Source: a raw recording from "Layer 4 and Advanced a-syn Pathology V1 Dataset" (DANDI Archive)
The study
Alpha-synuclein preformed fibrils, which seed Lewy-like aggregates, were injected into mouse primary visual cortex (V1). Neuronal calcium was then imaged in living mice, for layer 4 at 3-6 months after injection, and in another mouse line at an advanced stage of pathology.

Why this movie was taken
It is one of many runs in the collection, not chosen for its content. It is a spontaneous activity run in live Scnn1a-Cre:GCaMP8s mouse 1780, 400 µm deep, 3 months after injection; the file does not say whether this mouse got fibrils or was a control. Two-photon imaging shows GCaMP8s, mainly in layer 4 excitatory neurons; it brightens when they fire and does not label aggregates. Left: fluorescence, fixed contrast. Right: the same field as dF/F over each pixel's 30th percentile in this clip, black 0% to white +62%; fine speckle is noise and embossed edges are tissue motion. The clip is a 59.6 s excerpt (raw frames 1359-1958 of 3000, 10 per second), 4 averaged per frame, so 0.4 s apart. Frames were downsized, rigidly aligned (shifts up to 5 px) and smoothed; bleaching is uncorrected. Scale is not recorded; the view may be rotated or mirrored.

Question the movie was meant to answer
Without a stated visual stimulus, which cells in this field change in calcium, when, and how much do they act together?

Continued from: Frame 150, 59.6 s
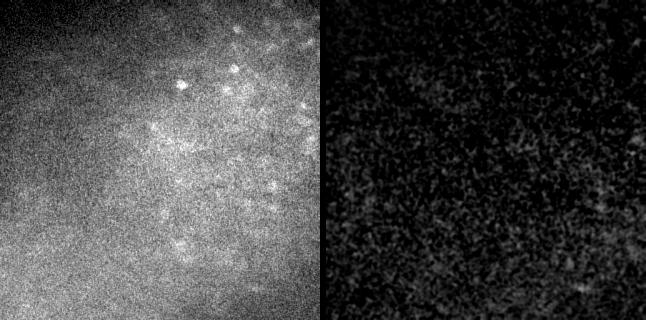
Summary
Layer 4 excitatory neurons in V1 integrate thalamic and recurrent input. When they spike, calcium enters and GCaMP8s brightens, then fades as calcium is cleared. Over this minute, most labelled somata stayed near baseline while a few fired in turn, several of them repeatedly. One neuron near the field's edge was active at 5.2, 14.0 and 16.4 s and again from 48.4 s. A steadily bright neuron burst at 34.0, 36.0 and 48.0 s, the strongest events of the clip. Another fired from 41.6 to 45.6 s with peaks near 42 and 44.4 s. Overlap was greatest from 47.2 to 53.6 s, and two neighbours fired in succession at 56.8 to 57.2 s. However, the brain was displaced sideways from 47.6 to about 53 s and then lengthwise, most at 56.4 s, and the set of visible cells changed too. Diffuse signal repeatedly surged (10.0, 24.8, 46.0 s) and collapsed, often within 0.4 to 0.8 s. These swings reached all parts of the field and did not change which cells were visible, so focal shifts explain them poorly; broad neuropil activity, partly out of focus, or a change in collected light fit better.

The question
Largely answered for this field. A minority of visible somata, mainly on the soma-rich side, change calcium, usually for 0.4 to 2 s and at different times. The clearest single events are at 5.2, 14.0, 34.0, 36.0, 44.4 and 48.0 s. Among seventeen active somata, measured against their surroundings, pairs are on average uncorrelated (mean r 0.005, against -0.001 ± 0.014 for traces shifted in time), and no more than four exceed their surroundings by 20% dF/F in any frame. A few pairs do rise together, the strongest at r 0.75, with overlap at 41.2, 47.2 to 53.6 and 56.8 to 57.2 s, but about 130 pairs were compared, and the later clusters coincide with tissue displacement. No population burst of somata is visible. The broad surges may be shared activity: in mouse V1 layer 2/3, neuropil is far more coherent than cell bodies (PMC5519560). Whether they are calcium or light cannot be settled here. Without movement and arousal records, or the mouse's treatment, the clip cannot show any effect of fibrils.

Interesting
1. The same few neurons fire again and again, some in paired episodes about 2 s apart (34.0 and 36.0 s; 42.0 and 44.4 s, the second without a full return to baseline). Slow fluctuations in local excitation or arousal could cause this. The repeats are fairly certain, the cause is not. Faster imaging with pupil and running records, over the full 3000 frames, would test it.

2. The greatest overlap (47.2 to 53.6 s, 56.8 to 57.2 s) mostly falls while the brain is displaced. Arousal could both move the animal and excite the cells, or the plane may simply have moved onto other neurons. Confidence is low. Volumetric imaging with a calcium-insensitive marker, then comparing correlation with time-shuffled traces, would separate these.

3. A few somata are bright throughout yet mostly flat in dF/F, but one of them gives the strongest bursts (34.0, 36.0, 48.0 s), so at least that cell remains responsive. High indicator expression is likely; raised resting calcium is possible. A co-expressed calcium-insensitive reporter or lifetime-based calcium imaging could separate these, and later staining for phosphorylated alpha-synuclein could check any link to aggregates.

